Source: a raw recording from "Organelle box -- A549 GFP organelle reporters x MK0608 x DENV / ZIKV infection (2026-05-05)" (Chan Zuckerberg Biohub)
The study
Live A549 human lung adenocarcinoma cells, each well with one GFP organelle marker and one mCherry virus reporter, are imaged with or without dengue or Zika virus, in MK-0608 (blocks viral genome replication) or DMSO vehicle.

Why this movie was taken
It is one of 16 fields of an uninfected well given 30 uM MK-0608, a drug-only control; uninfected DMSO and Zika-infected DMSO wells were also filmed with this marker. Top left: GFP-G3BP1, a stress granule marker (maximum projection, possibly not the cells' whole depth). Top right: label-free phase, one plane. Bottom left: mCherry pAL17, a Zika translocation sensor; from general knowledge, such sensors sit in the endoplasmic reticulum and enter the nucleus once cut by viral protease. Bottom right: merge, GFP green, mCherry magenta. Spinning-disk confocal, 0.353 µm per pixel. Only 4 frames, at 0, 6, 12 and 18 h after the first; the time of drug addition is not given. Cells can move, divide or detach unseen between frames. Display gamma 0.7, fixed contrast; bright parts can saturate. Bleaching, drift and focus are uncorrected. Not chosen for its content; it may be uneventful.

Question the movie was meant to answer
In uninfected cells given MK-0608, how do G3BP1 distribution, the sensor's location and brightness, and cell shape and number compare across 18 h?

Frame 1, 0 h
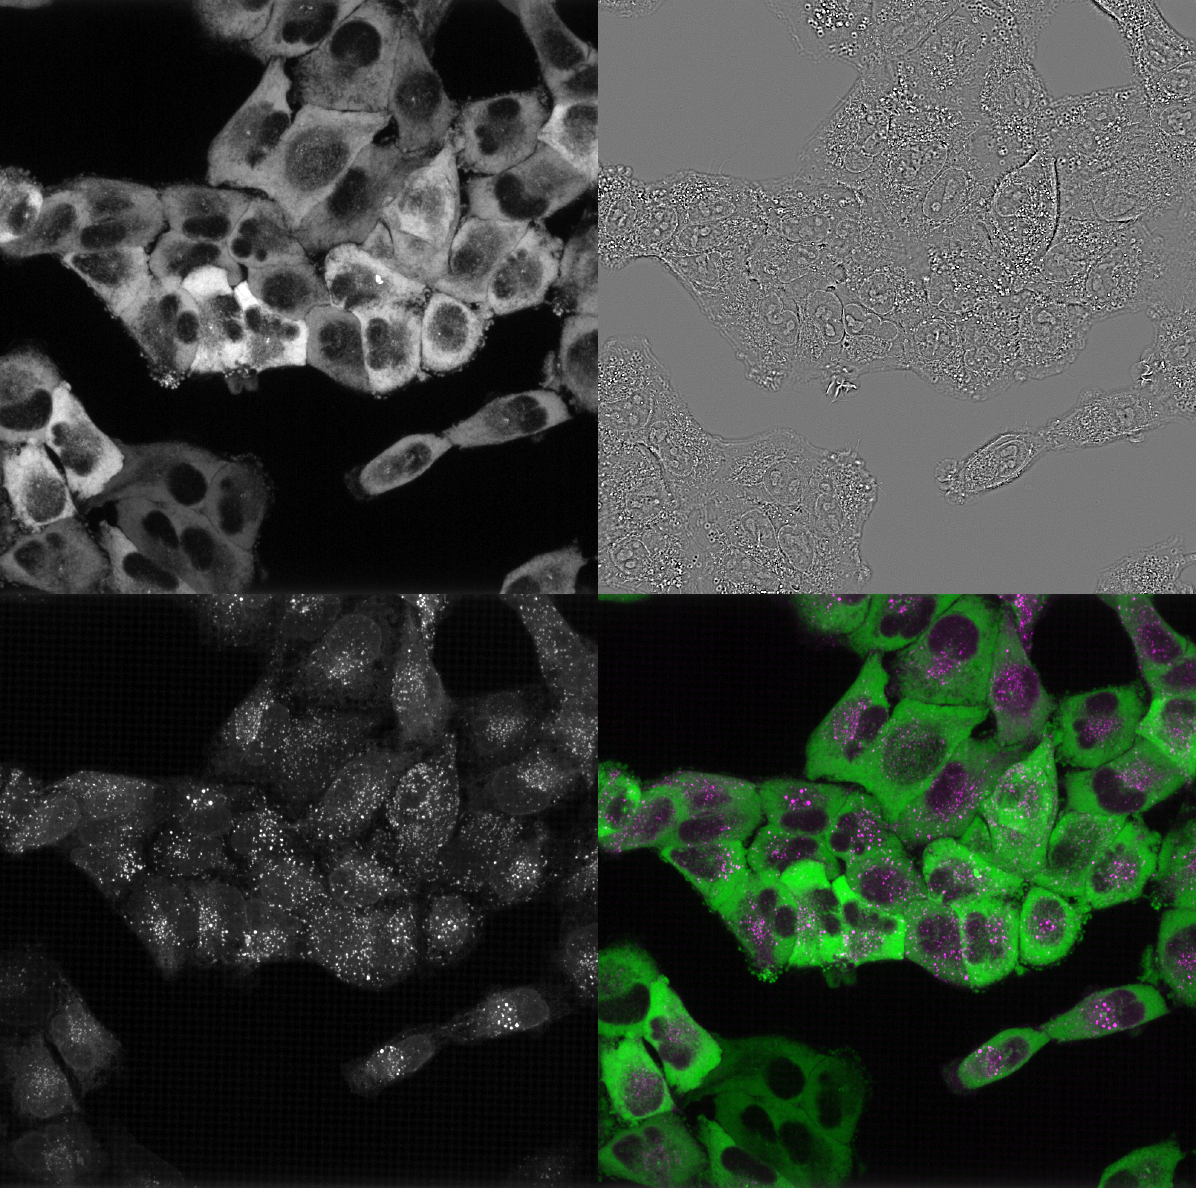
These A549 lung epithelial cells, growing as flat islands with open space between them, are uninfected, so they test what MK-0608 does to the host alone. MK-0608 is an adenosine analogue that stops viral RNA polymerases; with no virus to act on, any change would have to come from the drug, imaging or culture growth. G3BP1 is an RNA-binding protein that normally stays dispersed in the cytosol. When stress stalls translation and releases mRNA from ribosomes, it condenses with that mRNA into stress granules.

The cells look unstressed at this point. G3BP1 fills the cytoplasm smoothly and is low in the nuclei, with expression varying widely between neighbours. One cell holds a compact bright body and a few show fine specks, but the many cytoplasmic granules of a typical stress response are absent.

The sensor is brightest in puncta, many beside the nucleus, but it also lies in a faint cytoplasmic network and a thin rim round many nuclei, as expected if part of it sits in the endoplasmic reticulum and nuclear envelope. The puncta are probably lysosomes or aggregates, since mCherry resists lysosomal breakdown. Nuclei also carry a faint haze, a baseline that cannot reflect viral cleavage here, and one G3BP1-dim cluster has almost no sensor. Cells are spread and granular, some nuclei are lobed or paired, and two elongated cells joined end to end may be recent sisters.

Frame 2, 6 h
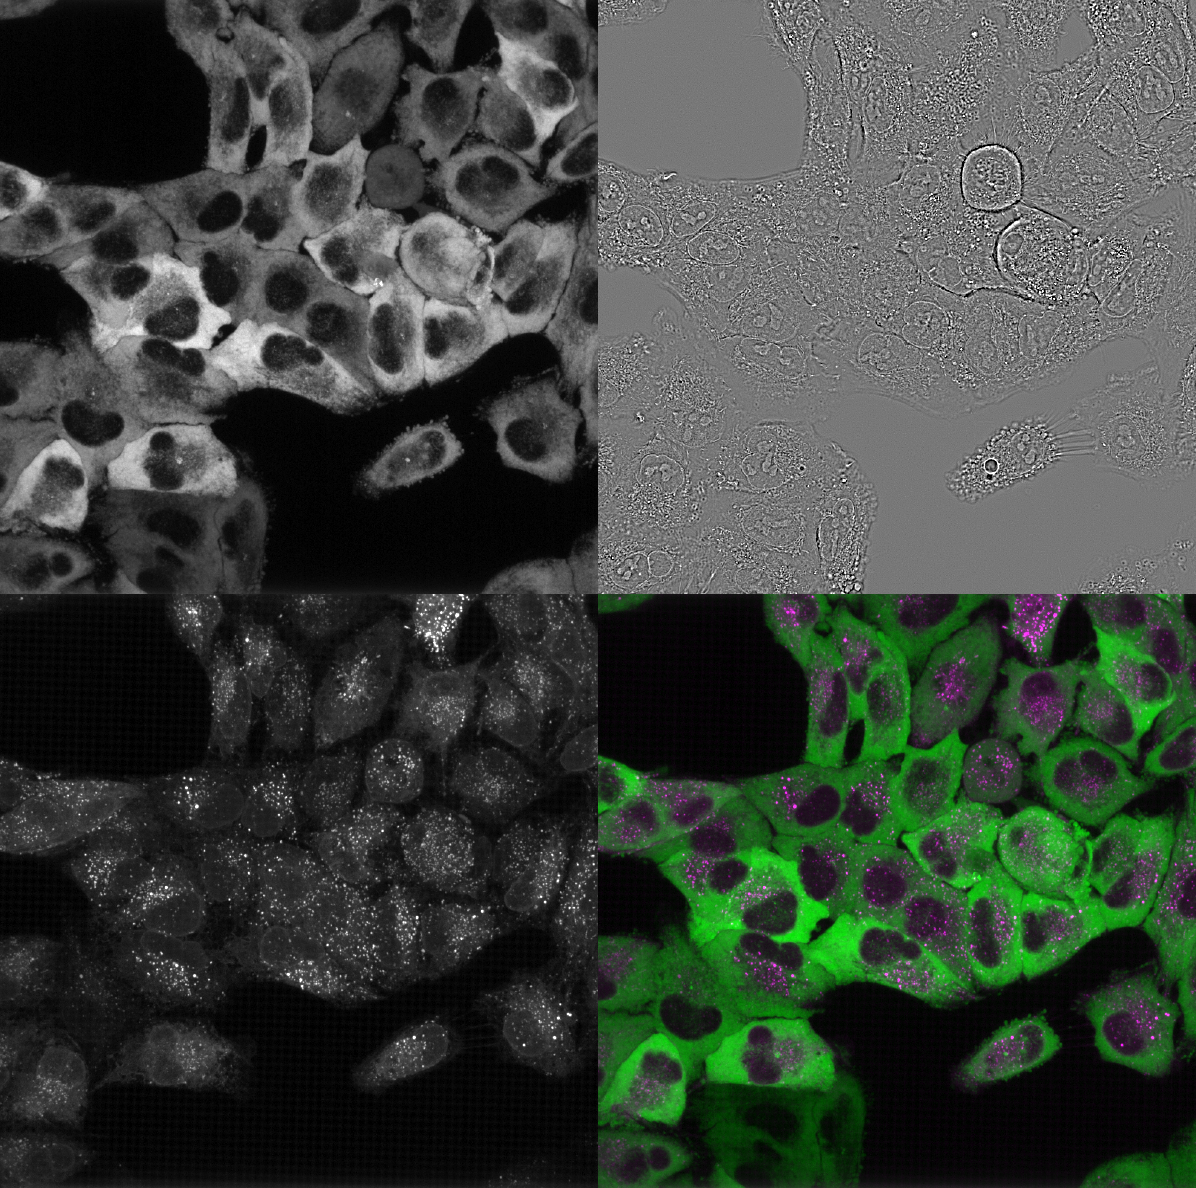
The culture keeps behaving like living, motile epithelium, with no stress response. G3BP1 is still smooth in the cytoplasm and low in most nuclei, so translation has probably not stalled broadly. The bright body persists in what looks like the same cell, now as a few clustered specks. That favours a local long-lived aggregate over a culture-wide stress granule response.

Cells have rearranged: the main island now joins the lower-left one across a former gap, its free edge is smoother, and the end-to-end pair has apparently separated. One partner stays elongated, with thin fibres stretching toward a well-spread cell that is probably the other; these are likely retraction fibres left as they pulled apart.

One cell has rounded into a ball about 22 µm across. G3BP1 fills it without a nuclear void, phase shows no nuclear outline, and fine fibres still tie it to the substrate. This makes mitosis, when the nuclear envelope breaks down, much likelier than death, though there is no DNA marker. A larger neighbour, apparently the cell that was already thick at 0 h, has rounded into a dome, and a bright, blebbing crescent is pressed along one side of it. The crescent could be a second cell wrapping round it or squeezed beside it. The sensor remains in puncta, with no general nuclear build-up, as expected without viral protease.

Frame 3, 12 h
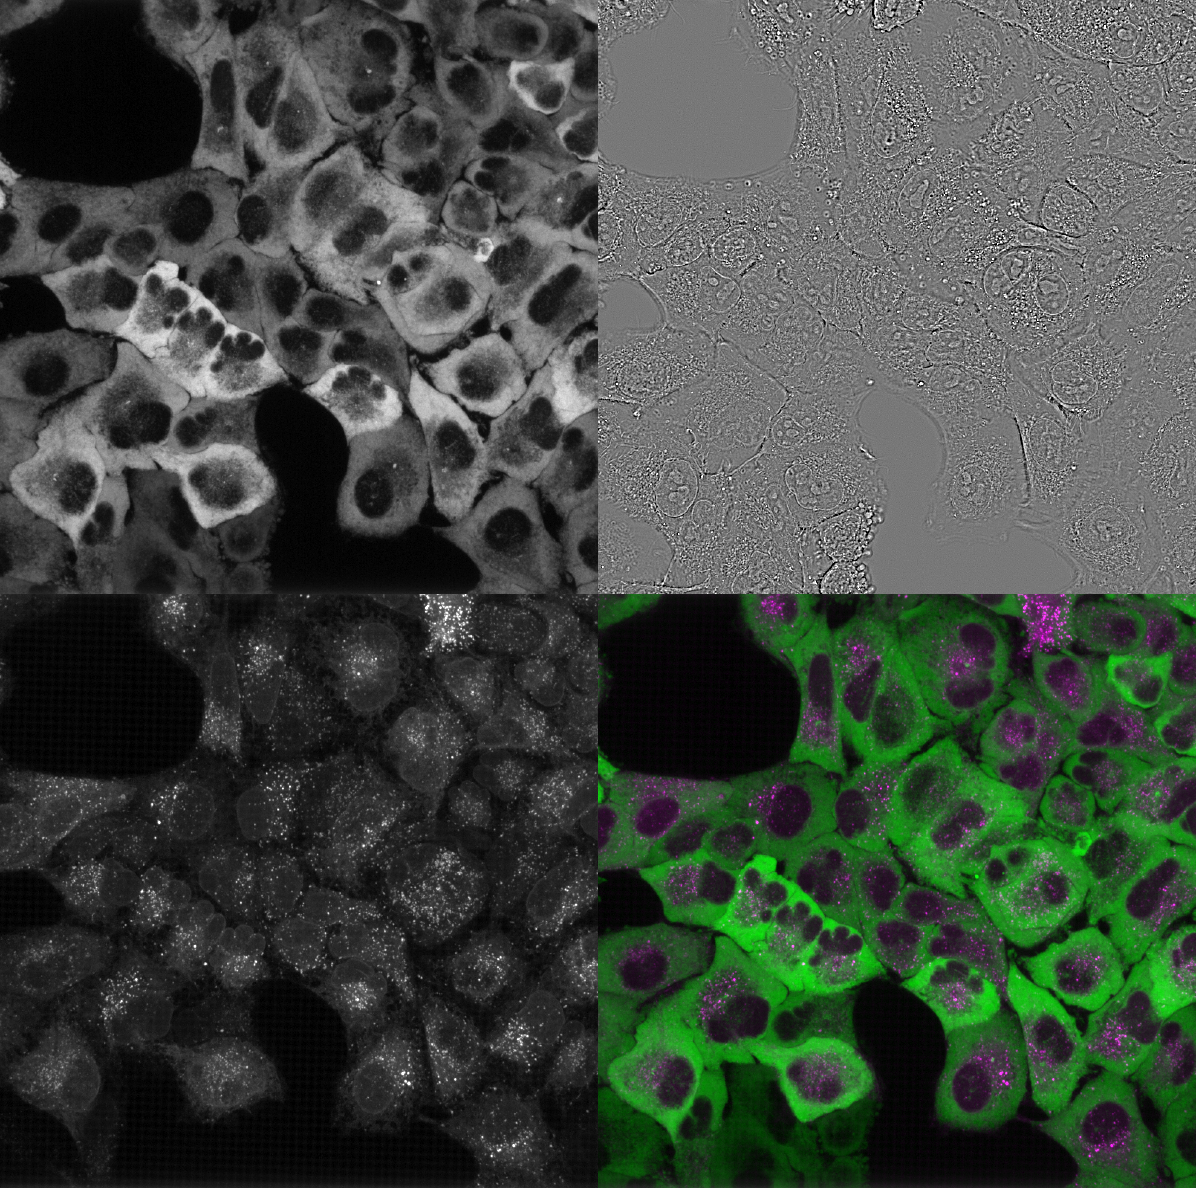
The culture is still spreading and closing its gaps: cells cover about 79% of the field, up from 68% at 6 h, so 12 h of filming in MK-0608 has not visibly blocked spreading or, probably, division. The open channel below the main island has narrowed, and the isolated elongated cell is no longer recognisable, perhaps absorbed into the sheet. The small mitotic-looking cell is gone; a flat pair near its place could be its daughters, though six unseen hours prevent proof. Two small rounded, blebbing cells side by side at the edge of the G3BP1-dim cluster may be another recent pair. The large domed cell has not vanished: at its place a big round-edged body encloses an inner outline and several nuclei, so one cell may lie within or over another.

Where two G3BP1-bright cells lay, there are now about four, three in a row, probably offspring inheriting high expression. Their nuclei are strikingly lobed. Uneven nuclear reassembly after mitosis could cause this, but lobing existed at 0 h and is also common in uninfected DMSO wells, so it need not be a drug effect.

G3BP1 remains diffuse, with only isolated specks; one still marks the spot where the bright body lay, now at a cell border. The sensor puncta have dimmed while the diffuse sensor around them has not, so its average level is nearly unchanged. Dilution or turnover of a stored pool would do this; bleaching or focus could contribute. Faint nuclear haze remains baseline.

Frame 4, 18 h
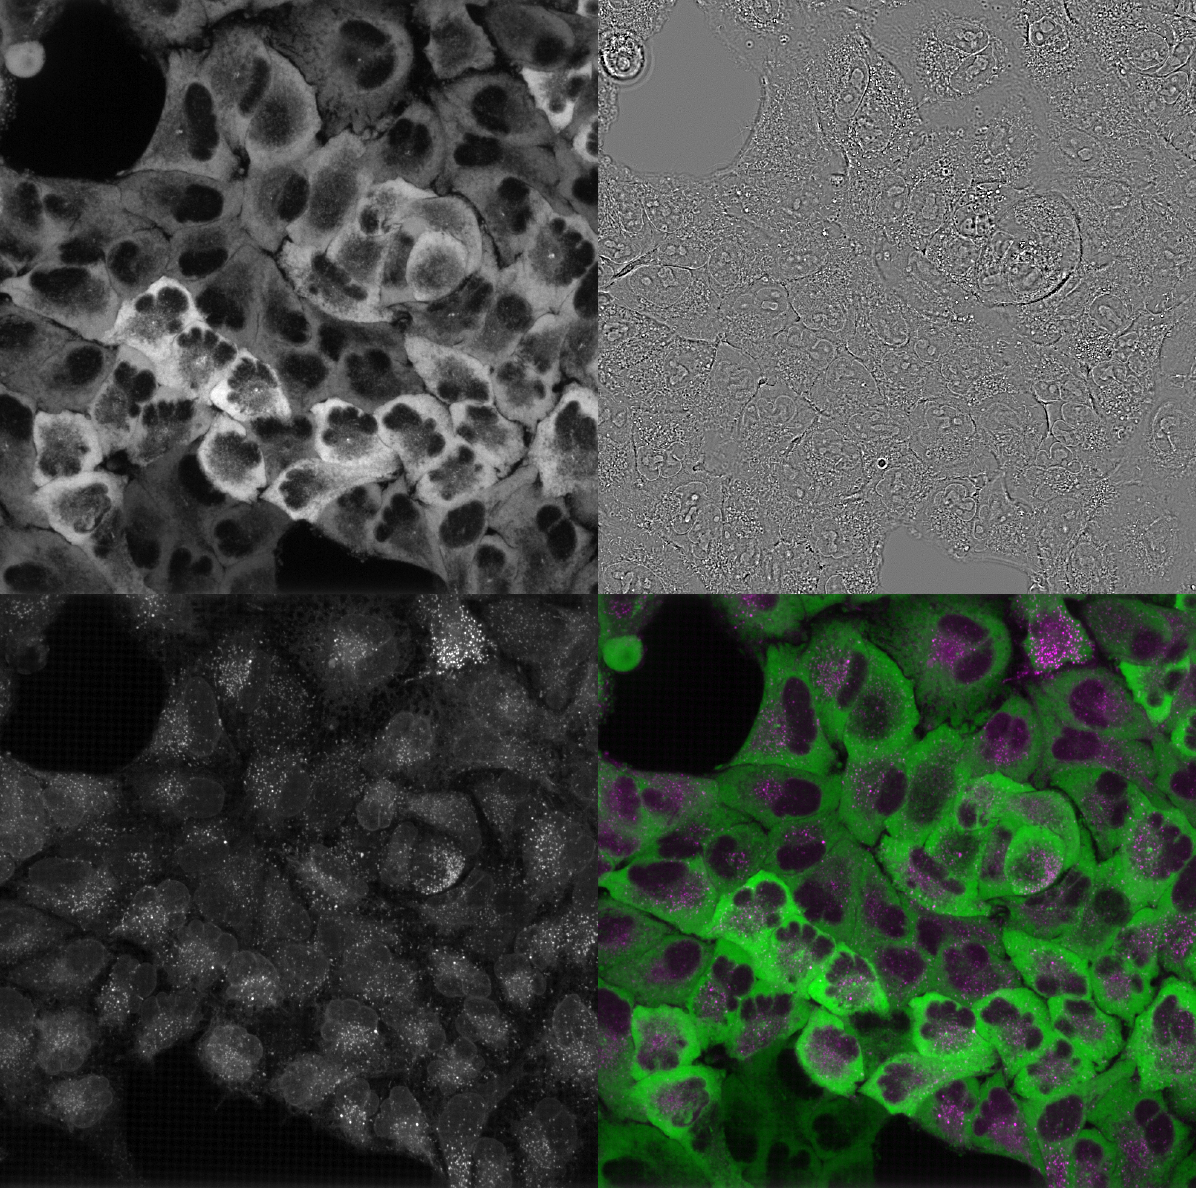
The epithelium keeps filling its open space without a stress response: cells have spread and crowded into most of the channel below the main island, the small gap on its left has closed, and cover has reached about 85% of the field. Growth has probably continued in the drug, though migration from outside also contributes.

More cells now have deeply lobed nuclei, especially the G3BP1-bright ones, with lobes curving around a cytoplasmic centre where sensor puncta gather. Repeated uneven nuclear reassembly after division is plausible, but crowding or cytoskeletal forces could also fold nuclei; in other A549 cultures, TGFβ-induced nuclear distortion depends largely on vimentin [PMC11647624]. Uninfected DMSO cells show similar lobing, so MK-0608 is not needed for it.

Beside them, one rounded cell about 20 µm across sits within the curved body of a larger neighbour, next to a squeezed nucleus. Nested outlines were already present here at 12 h, so this is a lasting arrangement. It may be cell-in-cell entry (entosis), although the projection could also stack overlapping cells. A separate round body in the upper gap is only about 14 µm across, refractile, and carries few sensor puncta; a detached or dying cell is likelier than a mitotic one.

G3BP1 remains diffuse, with isolated specks. The sensor's puncta are dimmer still over faint nuclear haze, without strong nuclear accumulation.

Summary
These uninfected A549 cells behave as a motile, probably growing epithelium. With no virus to inhibit, MK-0608 can reveal only its effects on the host. At 0 h the cells form islands covering about 59% of the field, with G3BP1 dispersed in the cytoplasm, as expected when translation is not broadly stalled. The sensor is mainly in puncta, probably lysosomes or aggregates, over a faint reticular and nuclear-rim signal. By 6 h neighbouring islands have joined, an end-to-end pair has separated, leaving probable retraction fibres, one cell has rounded, very probably for mitosis, and a larger neighbour has formed a dome. By 12 h the channel has narrowed, strongly lobed nuclei stand out in a row of G3BP1-bright cells, and the domed cell's place holds nested outlines. By 18 h cells cover about 85% of the field, lobed nuclei are more common, and one rounded cell appears to sit inside another. The upper gap remains open and holds a small, probably detached or dying, round cell. G3BP1 never assembles into widespread granules; isolated specks persist. Sensor puncta dim steadily while the diffuse sensor holds level.

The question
The movie answers this largely, for one field. All four frames show diffuse G3BP1 without a culture-wide granule response, although a brief response between frames would be missed. The sensor shows no nuclear gain: the nuclear-to-surrounding ratio stays at 1.0 to 1.3, as in uninfected DMSO fields (1.1 to 1.3), whereas in a Zika-infected DMSO field it climbs from about 1.5 to above 4 as bright G3BP1 granules form. Sensor puncta shrink from about 5.9% to 3.8% of the cell area, but similar declines in DMSO fields show that the drug is not the cause; dilution, turnover, bleaching or focus could be. Cells become more numerous and crowded through probable division plus possible immigration, and cover grows about as much as in DMSO (59 to 85% here; 61 to 74% and 61 to 86% there). There is no mass rounding or loss. Mitotic figures occur in the drug but looked rarer than in two DMSO fields; the sample is too small to say whether division slows.

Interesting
1. Lobed nuclei become more common, especially in G3BP1-bright cells (12 and 18 h), and also occur in DMSO and infected wells, so neither drug nor virus is required. Uneven nuclear reassembly, crowding, clonal inheritance or vimentin at the nuclear hollow, which matters in TGFβ-treated A549 cells [PMC11647624], could explain this. I am confident of the lobing, not its cause. Test: DNA, lamin and vimentin imaging every few minutes, scored blind across wells and G3BP1 levels.

2. A rounded cell lies within a larger neighbour's curved body at 18 h, where a domed cell with a crescent beside it stood at 6 h and nested outlines at 12 h. This could be entosis, which some adherent cancer lines undergo during division [PMC5505699], but overlap is possible. Test: z-stacks with membrane and lysosome markers, plus ROCK inhibition, which blocks entosis.

3. Reporter levels look regionally persistent: a dim cluster stays low in both reporters, while a cell at the upper edge stays far brighter in sensor than its neighbours from 6 h on. This suggests stable expression differences, perhaps clonal; I am moderately sure. That cell's puncta also fade by 18 h, so it does not rule out bleaching. Test: lineage tracking, sorting and regrowth, and a lysosome dye to identify the puncta.

